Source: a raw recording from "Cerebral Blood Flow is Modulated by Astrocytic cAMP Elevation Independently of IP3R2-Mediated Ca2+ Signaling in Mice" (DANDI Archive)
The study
Astrocytes wrap the brain's blood vessels. The authors ask whether raising astrocyte cAMP with bPAC, a blue-light-driven enzyme, changes vessel diameter, and whether this needs calcium release through the IP3 receptor type 2.

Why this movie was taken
It is one of many recordings, from a control mouse serving as comparison for bPAC mice; it was not chosen for what it shows. Male, 12 weeks, ketamine-xylazine anaesthesia; the file lists an Itpr2-mutant strain, but the caption says only control. Somatosensory cortex is seen from above with a one-photon macroscope. Albumin-mScarlet labels plasma, so surface vessels are bright. Left: fluorescence. Right: smoothed change from the first 18 s, -5% black to +5% white, grey none. Bright lines along both walls mean widening, dark lines narrowing; one of each means movement. Slow, even brightening can be background bleaching. Blue light is on 18.9-19.9 s; dimming of all vessels then is light leak. Clip 0-119.2 s, 150 frames, 4 raw frames averaged each (about 0.8 s). Small sideways shifts and broad brightness changes were corrected. Scale not recorded; vessel types not labelled.

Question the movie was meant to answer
Do surface vessels change in width or brightness around or after a blue-light pulse in a control mouse, and if so where and when?

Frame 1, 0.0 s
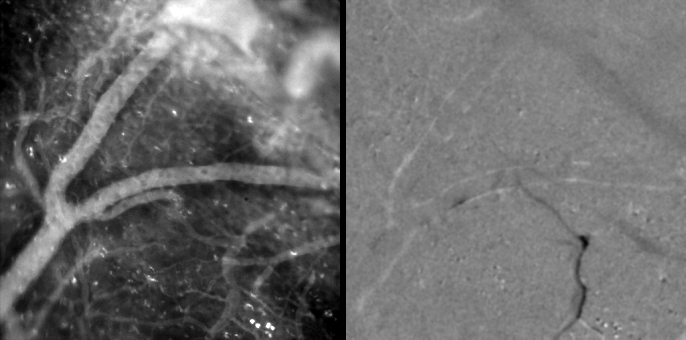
The surface vessels of somatosensory cortex are filled with albumin-mScarlet plasma. Smooth muscle and mural cells set arteriole calibre, while veins drain passively and are more compliant. Astrocyte endfeet wrap the vessels below the pia but are unlabelled here. In bPAC mice, blue light would raise astrocyte cAMP. This control tests what the vessels do without that drive, including spontaneous vasomotion and any effect of the light itself; in other work, trains of blue light alone dilated surface arterioles but not veins, in the olfactory bulb (PMC5290324).

A wide trunk forks into two broad limbs, probably veins given their calibre and shape, with finer branches between them. A companion vessel runs beside one limb, and the blurred bright structures probably lie in the overlying dura.

Before any light, the bed is already slightly away from its 18 s average. A narrow dark line follows one side of a wider winding vessel and continues into a fine branch. Without matching wall signals, it more likely marks blood with less labelled plasma than a narrowed vessel. Faint bright edges along the large limbs suggest marginally wider lumens, by less than 1%, whereas the companion's mixed bright and dark edges could be partly movement. A broad, diffuse dark band fits an out-of-focus vessel that is dimmer than average. The baseline is therefore not static.

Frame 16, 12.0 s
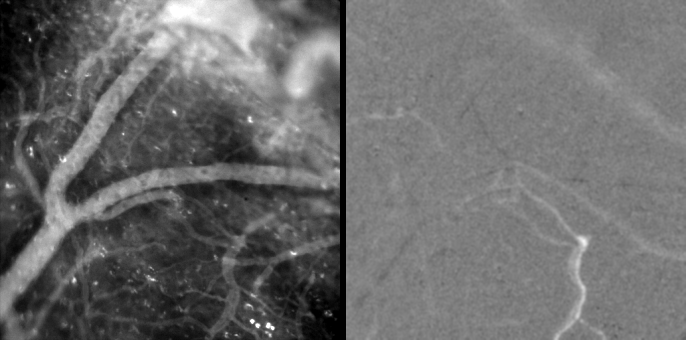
Before any blue light, this control bed fluctuates on its own, and the stream in the winding vessel does so repeatedly. It is dark at the start, bright near 4-5 s, dark again near 8 s and bright now, with near-neutral moments between. About 8 s per swing resembles vasomotion, but only a few cycles are visible.

The signal runs along a line inside a wider vessel and continues into fine branches meeting at its upper junction. That fits streams carrying varying ratios of labelled plasma to red cells, flowing side by side with little mixing; upstream vasomotion could still drive the changing supply. A lower side branch has its own course: it is dark from 5.6 to 7.2 s and bright from 8.0 to 9.6 s, when the main stream is dark or neutral.

The companion vessel's bright and dark edges alternate almost from one moment to the next, without a measurable change in width, so it is being displaced slightly. The large limbs lose their initial slight excess width by about 6 s and then stay near average. The diffuse out-of-focus vessel has become brighter than average. No sustained change has developed.

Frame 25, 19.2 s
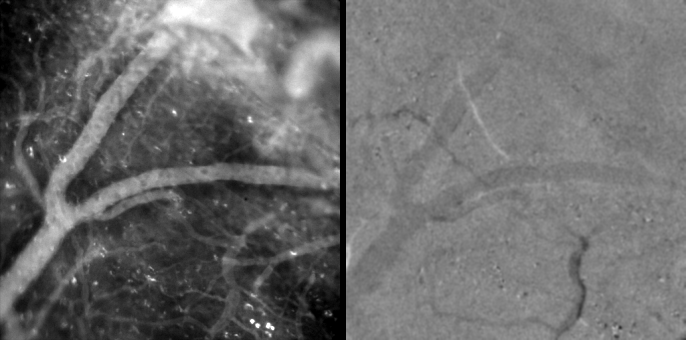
The control bed is now under blue light, and the large, probably venous limbs dim evenly across their lumens without paired dark walls. That fits light leak rather than constriction, so this frame cannot show a vascular response.

Before the pulse, the stream in the winding vessel faded, darkened by 16.0 s, brightened at 17.6 s and is dark again now. Reversals within about a second weaken my 8 s vasomotion rhythm and favour changing proportions of labelled plasma and red cells. At 16.8 s the lower side branch was bright while the main stream was dark, as expected if inflows vary independently.

The companion vessel and its neighbouring limb swung one way at 14.4, 16.0 and 17.6 s and the other at 15.2, 16.8 and 18.4 s. Both vessels move together and the companion's width does not change measurably, so this is tissue displacement, probably from breathing or pulse, rather than narrowing. A fine branch running toward the large limb is bright, but was also bright at 16.8 s, so the light did not start this change.

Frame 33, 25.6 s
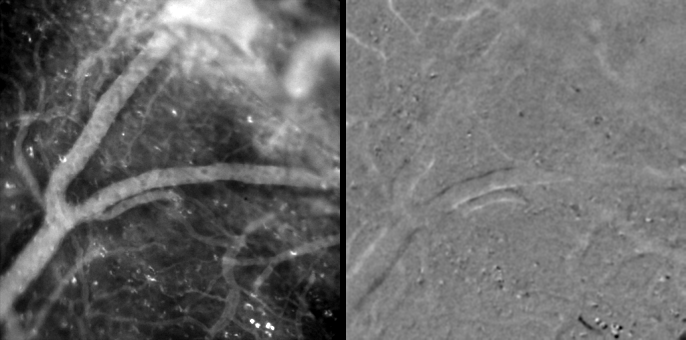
Once the blue light ends, the control bed shows no sustained dilation or constriction. The large limbs lose their even dimming by 20.0 s, and such an immediate return supports light leak. Their apparent width is about 1% greater from 20.0 to 24 s than just before the pulse, then settles. A similar excess was present during the first 4 s of the recording, so this brief, barely measurable change cannot be credited to the light.

At 20.0, 22.4 and 25.6 s, the companion and its neighbouring limb have one dark and one bright wall, so they are also displaced. The trunk shifts the opposite way, suggesting local deformation that survives correction, probably from breathing or pulse. The pattern largely reverses at 24.8 s.

The winding vessel carries a thin dark stream from 21.6 to 23.2 s, which clears by 24.8 s while the lower side branch stays dark. At 21.6 s its two lower branches carry opposite signals, again favouring separate streams with different plasma fractions.

Thin vessels beyond the left limb brighten from about 22.4 s, peak near 23-25 s and then fade. They probably hold more labelled plasma, but similar fluctuations before the pulse prevent attributing this to light.

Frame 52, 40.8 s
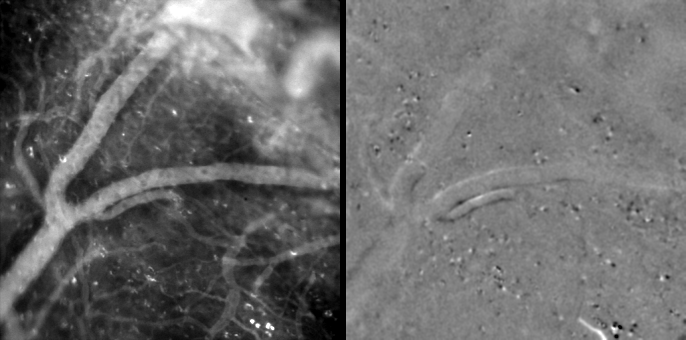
The control bed keeps exchanging streams of different plasma content and shifting with the tissue, with no sustained change in calibre. The winding vessel's main stream is bright at 28.0 s, dark at 30.4 s, bright again at 36.0 s, dark at 38.4 s and faint now. At 36.0 s its lower part is already bright, but the straight fine vessel at its upper junction brightens fully only at 36.8 s. So far, changes reach this fine vessel about half a second after the lower stream, so blood probably runs up the winding vessel and leaves through it.

The lower side branch behaves independently: dark until 26.4 s, it is bright at every moment sampled from 28.0 s, even when the main stream is dark. That favours separate supplies over shared narrowing. Its switch comes about 7 s after the light, but it also switched between dark and bright before the pulse, so the light need not be the cause.

The companion and neighbouring limb reverse their wall pattern by 33.6 s, swing back at 36.0 s and reverse strongly now. Moving together, they are displaced, probably by breathing or pulse. The limbs' lumens are slightly brighter without paired bright walls; this has risen slowly since before the light, so background bleaching is likelier than dilation.

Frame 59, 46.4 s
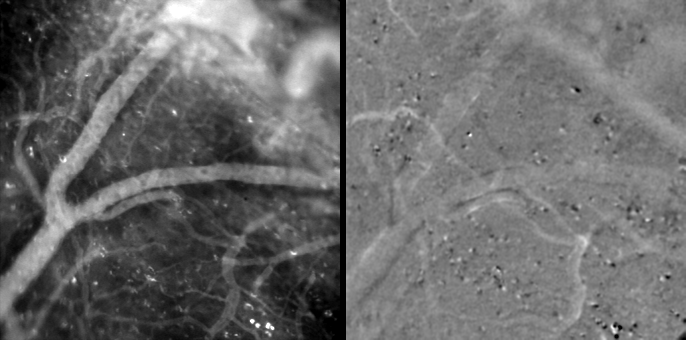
The control bed still carries shifting streams of plasma-rich blood rather than developing a lasting change in calibre. The winding vessel's main stream is bright by 42.4 s, together with the lower side branch. By 43.2 s the side branch has faded while the main stream stays bright, again pointing to separate supplies. The stream is nearly gone at 44.8 s, then returns now and extends into the fine vessels at its upper junction. Because those vessels have so far changed about half a second after the lower stream, they are more likely outlets than sources.

A fine vessel beyond the left limb brightens from about 42.4 s, clearly by 44.8 s, and can be traced across that limb to the other one. It has probably gained labelled plasma, though slight widening too small to resolve is possible. Brightening in that region has come and gone before, so a link to light given over 20 s earlier is weak.

The companion and both limbs swing strongly at 42.4 and 45.6 s and weaken or partly reverse between and after, as expected of displacement. Faint paired dark walls on the right limb at 43.2-44.8 s do not persist.

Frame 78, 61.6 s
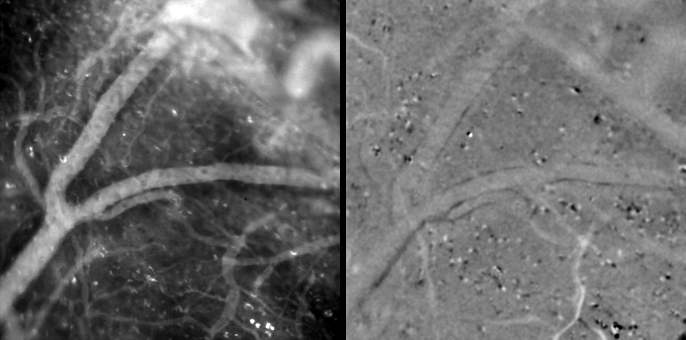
The control bed still swaps plasma-rich and cell-rich streams without a lasting change in calibre. The winding vessel's main stream fades by 48.8 s and is dark at 51.2 s, while the lower side branch is bright. At 54.4 s both are strongly bright, along with the straight fine vessel at the upper junction. The side branch then reverses within about a second and stays evenly dark from 56.0 to 60.8 s, the strongest dimming so far; a steady column of densely packed, perhaps slowed, red cells would explain it. Meanwhile the main stream is dark at 57.6 s, near neutral at 59.2 s and bright again now. These mismatches again favour separate supplies. The side branch's earlier bright run was therefore not a lasting switch after the light.

The fine vessel beyond the left limb fades by 54.4 s, so its gain was transient too.

The right limb and companion are displaced together, one way at 54.4 and 59.2 s and the other at 56.8 s. Parts of the right limb look 1-2% wider at 56.0 s, then have paired dark walls now, about 1% narrower. Such brief swings in both directions could be slight passive calibre change, but a small focus shift would look similar, and they cannot be separated here.

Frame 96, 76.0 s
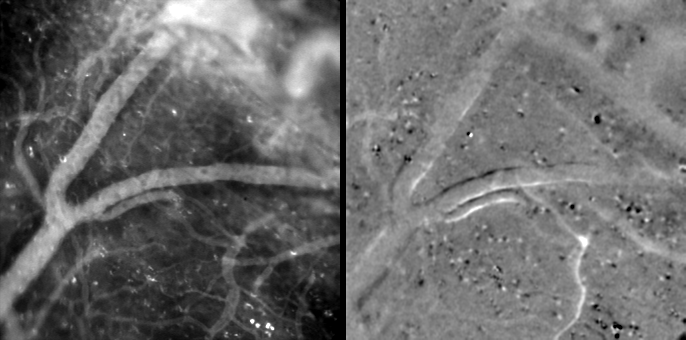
The control bed still redistributes plasma and red cells without a lasting change in calibre, now almost a minute after the light. The winding vessel's main stream weakens by 64.0 s and is barely above baseline at 65.6 s, while the lower side branch is dark, so that branch is then probably carrying more red cells. By 68.8 s the side branch has turned bright, and at 71.2 s it is near neutral while the main stream, its upper junction and the straight fine vessel there are bright. All three dim somewhat at 73.6 s and are strong again now, as expected if the fine vessel carries the same blood onward from the stream.

The right limb's paired dark walls become one-sided at 64.0 s, return only faintly and are replaced now by opposite edges, so the possible narrowing was not sustained. From 73.6 s both limbs and the companion shift together toward the companion's side, strongly by now. Shared tissue movement, perhaps from breathing or pulse, explains this better than dilation. The large lumens have slowly become brighter at a nearly steady rate, with no matching rise in width, which fits bleaching of the background.

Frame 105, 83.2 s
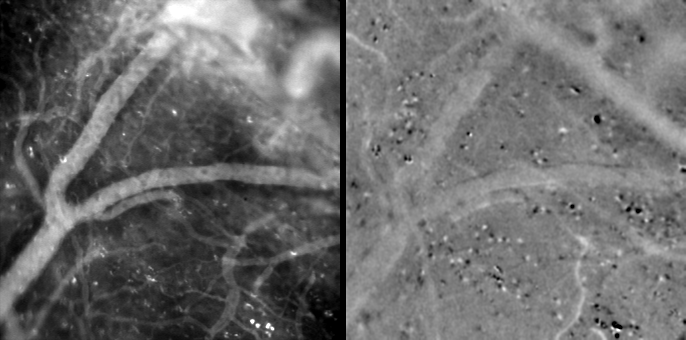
The control bed is still moving with the tissue and redistributing plasma, over a minute after the light, without widening or narrowing. The limbs and companion swing together at nearly every sample: displaced at 77.6, 79.2 and 80.8 s, and largely back at 76.8, 78.4 and 81.6 s. Such fast, coordinated swings fit breathing or pulse better than wall contraction, although samples 0.8 s apart cannot give the true rhythm.

The winding vessel's main stream weakens by 76.8 s, strengthens by 79.2-80.0 s, almost disappears at 80.8 s and is moderately bright now. The lower side branch is dark at 76.8 and 80.0 s, while the main stream is above baseline, again fitting separate supplies.

A small patch at the trunk's margin, just downstream of the fork, brightens at 80.0-81.6 s and is gone now. It stays in place, so it may be plasma-rich inflow from an unseen branch or briefly held labelled material. The large lumens remain slightly brighter and the diffuse out-of-focus vessel has gained by a similar amount, about 1%, without paired wall signals, so slow background bleaching could account for most of both.

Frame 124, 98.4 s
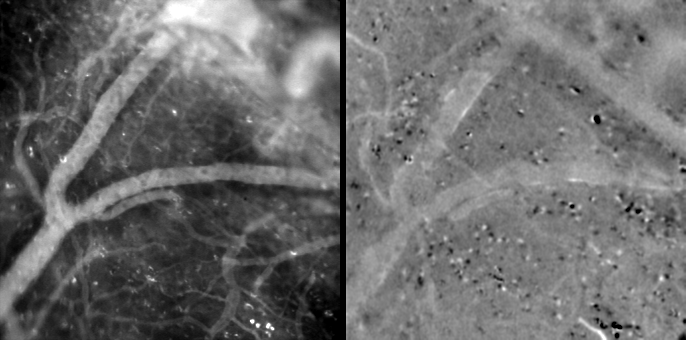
The control bed is still mixing plasma-rich and cell-rich supplies, almost 80 s after the light, with no sustained change in calibre. The winding vessel's main stream is strong with its upper junction at 85.6 s, broadens at 88.0 s, is dark at 91.2 s, broad and bright at 93.6 s, and nearly gone now. The lower side branch is strongly bright now without it, again fitting separate supplies. The broadening probably reflects a plasma-rich stream occupying more of the lumen rather than a wider vessel.

The right limb and companion are displaced together at 85.6, 87.2 and 97.6 s and settle between and after, so tissue movement remains the likeliest cause. From 96.8 s both limbs also measure about 1% wider, with bright but mostly one-sided edges. This is as large as the brief excess just after the light, which shows that such changes also arise long after it.

Fine vessels beyond the left limb, including one reaching the fork, brighten now, probably with more labelled plasma. The diffuse out-of-focus vessel has dimmed since 83.2 s, so its earlier gain was at least partly reversible, which steady bleaching alone would not explain.

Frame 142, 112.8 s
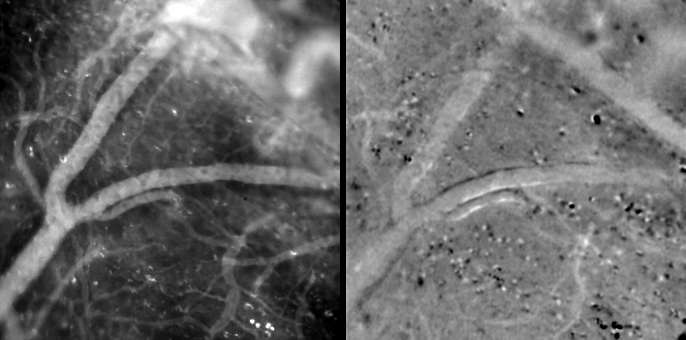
Over 90 s after the light, the control bed is still redistributing plasma and red cells, with no sustained change in calibre. Plasma-rich blood returns to the winding vessel's main stream by 100.8 s and peaks near 103.2 s. At 100.8 s a curved fine vessel brightens with the upper junction; by 103.2 s the straight one is clearly bright too. Both have tended to follow the lower stream by a fraction of a second, so the junction probably divides the stream between them. The stream almost disappears at 105.6 s and is moderately bright now. The lower side branch is strongly bright at 110.4 s while the main stream is weak, then fades as that stream returns, again fitting separate supplies.

The right limb and companion shift together toward the companion's side at 100.8 s, settle at 103.2 s, and stay displaced to varying degrees from 105.6 s, strongly now. The trunk's dark lower margin suggests an opposite shift, as in local tissue deformation; slow drift may add to breathing or pulse. Fine vessels beyond the left limb brighten only briefly, at 105.6 s. The diffuse out-of-focus vessel brightens again, so its signal continues to fluctuate.

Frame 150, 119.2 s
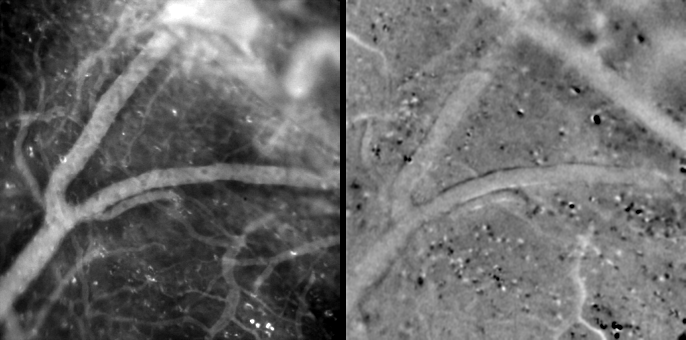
The control bed ends the recording still redistributing plasma and red cells, 100 s after the light, with no sustained change in calibre. The winding vessel's main stream fades by 113.6 s, darkens first in its lower part at 115.2 s and along its length at 116.0 s, is near neutral by 116.8 s and is bright again now. That order again fits blood entering at the lower end and running toward the upper junction. The lower side branch is bright from 114.4 s onward, even beside the dark stream, so the two probably draw on separate supplies.

The right limb and companion lose their shared displacement by 113.6 s, regain it at 116.0 s, lose most of it by 116.8 s and regain it now. These fast swings, probably breathing or pulse, ride on a slow drift: since about 73 s the average position has stayed shifted toward the companion's side.

A fine vessel far beyond the left limb brightens from about 116 s, probably with more plasma. The large lumens end about 1% brighter after a slow, steady rise without paired bright walls, most simply background bleaching. Overall, no vascular response here can be tied to the light. Limb width stayed within about 2% throughout, so only smaller dilation of these vessels could have been missed.

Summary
Albumin-mScarlet marks plasma, so a lumen's brightness depends on its width, its ratio of plasma to red cells, and focus. The control bed was already fluctuating before the light. The stream in the winding vessel was dark at 0 s, bright at 12.0 s and dark again at 19.2 s. Under blue light the large limbs, probably veins, dimmed evenly and recovered by 20.0 s, as expected of light leak. Afterwards the winding vessel kept alternating between plasma-rich and cell-rich streams, for example bright at 54.4 s, dark at 91.2 s, bright near 103 s, dark at 116.0 s and bright at 119.2 s. These changes reached its lower end first, the upper junction about 0.35 s later and the straight fine vessel beyond about 0.5 s later, so blood probably runs in that direction. Its lower side branch varied independently and stayed evenly dark from 56.0 to 60.8 s. The right limb and companion vessel swung together at almost every sample, probably with breathing or pulse, on top of a slow drift from about 73 s. The large lumens brightened steadily by about 1% over the recording. No lasting calibre change developed.

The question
Largely answered for the large vessels: none showed sustained widening or narrowing after the pulse. The limbs measured about 1% wider from 20.0 to 24 s, but they did so too at 0-4 s and near 97 s, when the excess was as large, and briefly more at 56.0 s. At 61.6 s they were about 1% narrower. Limb width stayed within about 2% throughout, whereas arterioles in bPAC mice of this dataset show clear paired bright walls. Brightness did change: the winding vessel's stream reversed before and after light, fine vessels beyond the left limb brightened transiently near 23-25 s, and the large lumens brightened slowly from before the pulse, as also seen in another control. None can be tied to the light, given the 18 s baseline, one pulse and no unstimulated period of equal length. Arterioles are not identified, and these are the vessels that blue light alone dilated in other work, where veins did not respond (PMC5290324). The frame at 19.2 s is uninterpretable because of light leak.

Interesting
1. The winding vessel carries streams whose plasma content changes within seconds, often out of step with its side branch (59.2, 98.4, 110.4, 116.0 s). Varying haematocrit from separate inflows could cause this, and the side branch's long dark spell could be a slowed column of red cells. I am fairly confident of separate supplies and of the flow toward the upper junction, less so of the cause. A vessel that divides there need not be a venule. Fast imaging of labelled red cells in each branch would test this.

2. The large lumens brighten at a nearly steady rate that begins before the light, while tissue beside the diffuse, possibly dural vessel darkens. Background bleaching, with broad brightness divided out, explains this most simply; the diffuse vessel also fluctuates over seconds, with a dip near 98 s. My confidence in any vascular cause is low. Two-photon line scans and no-light trials would separate these.

3. The trunk shifts opposite to the proximal right limb and companion throughout (clearly at 25.6 and 112.8 s), suggesting rotation or local deformation of the cortex left after the shared shift was corrected. I am confident of the movement, but its breathing or pulse origin is a guess, because samples 0.8 s apart cannot show the rhythm. Faster imaging with respiration and ECG recordings would test it.

